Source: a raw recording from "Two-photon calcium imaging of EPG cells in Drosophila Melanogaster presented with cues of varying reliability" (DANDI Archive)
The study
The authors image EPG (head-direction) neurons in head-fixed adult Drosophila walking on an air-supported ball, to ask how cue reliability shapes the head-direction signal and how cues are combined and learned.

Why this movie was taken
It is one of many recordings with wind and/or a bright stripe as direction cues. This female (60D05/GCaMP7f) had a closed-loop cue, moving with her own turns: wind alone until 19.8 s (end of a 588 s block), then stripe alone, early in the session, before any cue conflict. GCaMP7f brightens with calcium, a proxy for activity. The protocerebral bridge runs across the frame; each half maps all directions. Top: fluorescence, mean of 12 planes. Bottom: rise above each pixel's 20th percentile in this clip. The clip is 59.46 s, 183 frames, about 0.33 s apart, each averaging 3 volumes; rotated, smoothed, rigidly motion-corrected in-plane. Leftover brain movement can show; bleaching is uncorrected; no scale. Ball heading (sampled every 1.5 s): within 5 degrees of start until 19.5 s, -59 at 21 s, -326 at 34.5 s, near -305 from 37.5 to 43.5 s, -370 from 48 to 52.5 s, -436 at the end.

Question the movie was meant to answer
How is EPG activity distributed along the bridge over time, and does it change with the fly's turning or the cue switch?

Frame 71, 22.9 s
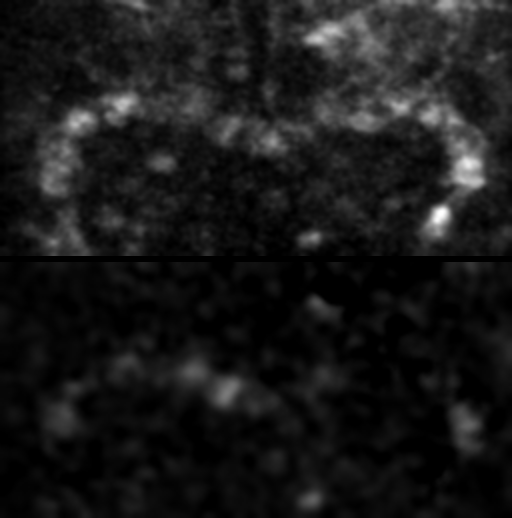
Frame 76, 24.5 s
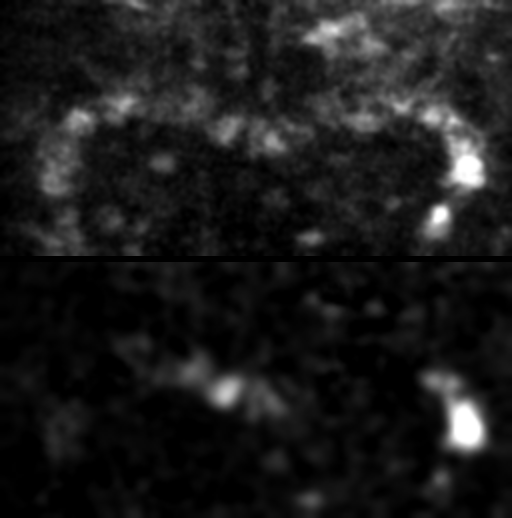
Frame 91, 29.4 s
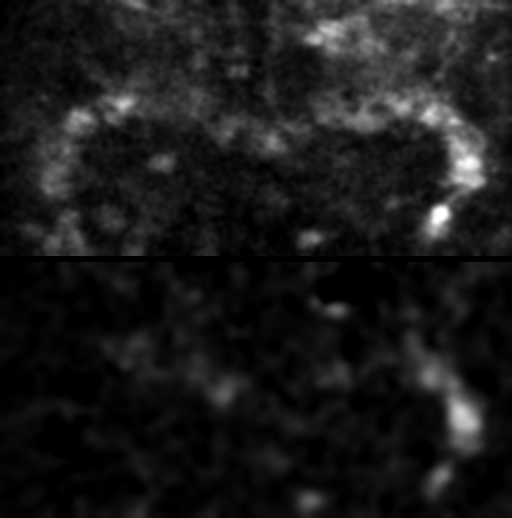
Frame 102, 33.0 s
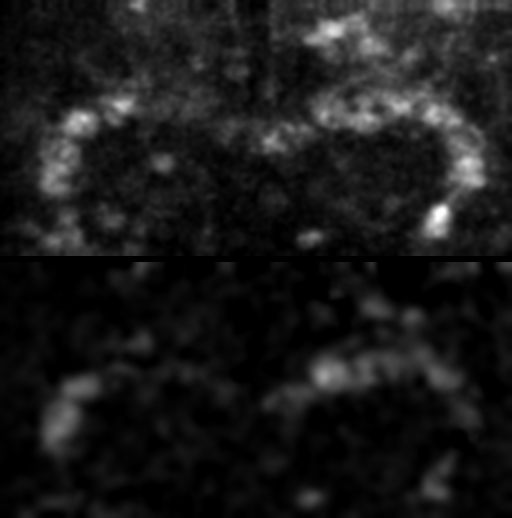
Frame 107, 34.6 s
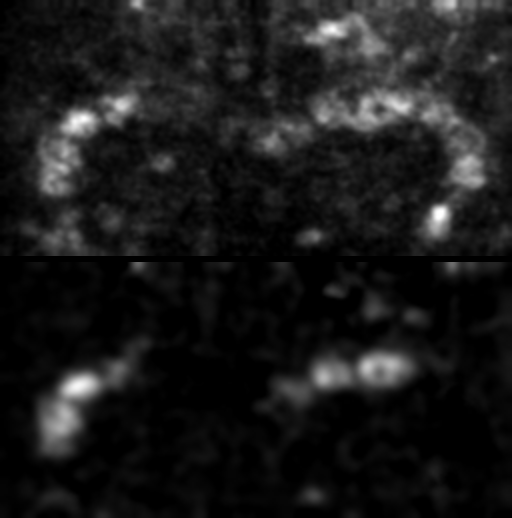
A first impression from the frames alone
Stick-slip compass: a mismatch builds during a turn, persists, then is cancelled in one late jump. Seen: the bump falls back toward its wind-period site at 22.9-24.5 s and stays near it until about 32.3 s, while heading runs from about -92 to beyond -187 degrees. It then crosses about half the ring by 33-34.6 s. It holds there, advances about 60 degrees with a 61 degree turn at 44-46 s, and returns to the wind site at 47.4-51.0 s with only about 4 degrees of recorded turning. That return comes when the fly is about 10 degrees from its start heading, after roughly one full lap. Inference: bump and fly may complete the same lap, but the bump moves in holds and jumps, with the final correction perhaps triggered by the stripe reaching its original place. A simple gain below one does not predict the late correction, and constant lag does not predict the long hold. A weak cue anchor just after the switch, or a pinned ring, could. This is the strongest observation, but it is one lap in one fly.

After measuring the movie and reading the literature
A fly's compass slips, then snaps back
Once in one walking fly, the brain's compass signal lost step with a turn, stayed wrong by roughly 160 degrees for about 15 seconds, and returned to its earlier place while the fly hardly turned, with activity at both places for over two seconds.

The claim that survives is narrow: 1 event, in 1 of 4 decodable movies. Three things it needs could not be tested: full-rate heading, stripe position and the rest of the session. Its cause is therefore unknown.

EPG neurons carry a bump of activity that should move along the bridge as the fly turns. I traced the bridge and decoded the bump in each half separately; the halves agree to a median of 8 to 14 degrees. After the cue switch the fly turned about 60 degrees and the bump followed. It then slid back and stayed near its wind-period site until 32 s while heading went on, so an error of about 160 degrees built up. It persisted to 46.7 s. Between 46.5 and 50.6 s, with 4 degrees of recorded turning, the bump was again at the wind-period site.

The reader's 'holds and jumps' is too broad. The crossing at 33 s goes with a 139 degree turn and leaves the error as it was. There is one slip and one return. Nor is the return a lasting correction: the offset varied by about 60 degrees in the last six seconds, and over the clip as a whole the expected tracking sign is not favoured on dF/F.

The return itself is unusual. For 8 consecutive frames one bump fits badly and two bumps fit well; no other run of 3 or more such frames occurs in 732 frames of four movies. A looser index was unspecific. An abandoned site faded within 1 s at 33 s, so the indicator does not explain the overlap. Averaging 3 volumes is too short to do so. A dim wedge on the forward route and averaging of planes leave some doubt; a simulated sweep predicts a passing peak that was not seen, but it fitted the end state poorly. Direction, and so completion of the lap, is undetermined.

I favour a poor tie between bump and heading after the cue change, followed by input that restored the old site. Slow turning alone does not explain it: the bump held at 16 degrees per second and tracked at 17, though slow-turn gain was lower in 3 of 4 movies. Chance return remains a serious rival.

Published models and the fly work they cite already have slow-turn failure and two-bump jumps for large imposed shifts (PMC9286743). Mouse resets rotate without a second bump (PMC10060160). In the passages read, the source paper does not describe this event. What is left as new is a single unprompted example.

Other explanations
1. Random wandering of the offset, with the return to the old site by chance (about 25%). For: one event; a chance landing within 30 deg is about 1 in 6; offset varies by about 60 deg again after 53 s; bumps in flies 57 and 51 also depart from heading. Against: the return site matches closely, and the two-bump run is unique among 732 frames.
2. Pure failure to integrate slow turns (about 10%). For: lower slow-turn gain in 3 of 4 movies. Against: 16 against 17 deg/s comparison above; it does not explain the slide back or the return.
3. Imaging or averaging effect (about 8%). Frames average 3 volumes (0.33 s) and 12 planes. Time averaging cannot make a 2.3 s two-bump state, and residual in-plane shift is below 0.1 px. A wedge of low dynamic range lies on the forward route. A simulated single sweep through the measured gains predicts a clear gap peak (forward) or midline peak (backward) in passing; the observed gaps stay near 0.05-0.22 without an ordered peak. That simulation fitted the final right-half amplitude poorly (0.10 against 0.5-0.6), so it is weak evidence. Motion in z is untested, since the planes are averaged.
4. Hidden turning between samples or misalignment (about 4%). Against: heading is flat over 48-52.5 s, and bump and heading onsets agree within about 0.5 s at 20.9 and 44.4 s. Full-rate data would settle it.
5. Ring with a few pinned positions (remaining few percent): not separable with one lap.

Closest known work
Nearest: PMC9286743 (opened, passages), a model of the fly ring. Same: integration fails for slow turns, reported there as matching Seelig & Jayaraman 2015; for large shifts a new bump appears before the old one goes, with the change from smooth motion near 90 deg, reported as matching Kim 2017. Differs: the shifts there are imposed by stimulation.
PMC5440168 (opened, passages): its model bump gets stuck in small turns but the authors did not see this in imaging; they saw slow offset shifts in darkness and large bump moves in small turns when P-EN output was blocked. Differs: darkness or block, not a closed-loop stripe.
PMC10060160 (opened, passages): mouse network can return to baseline orientation after brief conflict; resets were continuous without secondary bumps. Differs in species and in form.
PMC12724720 (opened, passages): in flies the bump-cue offset is mostly recalled when a cue returns and drifts in darkness; no moment-by-moment reset in what I read.
Seelig & Jayaraman 2015 and Kim 2017 not opened.
Left as new: one example of a large two-site return in closed loop with no cue shift and almost no turning.

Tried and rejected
Repeated stick-slip: rejected, because the 33 s crossing goes with a turn of about the same size. Pure slow-turn failure: weakened by 16 against 17 deg/s and by fly 51. Loose two-bump index: not specific (75 of 183 frames), replaced by a strict one. Travel direction: neither route shows a moving peak. Sweep simulation: run, but matches the end state poorly. Indicator decay: rejected by the 1 s fade at 33 s. Extraglomerular bright spots as independent evidence: not used, because the upper cluster lags. Lasting correction: not supported, offset varies after 53 s. Repeat in other flies: none found in 3 decodable movies.

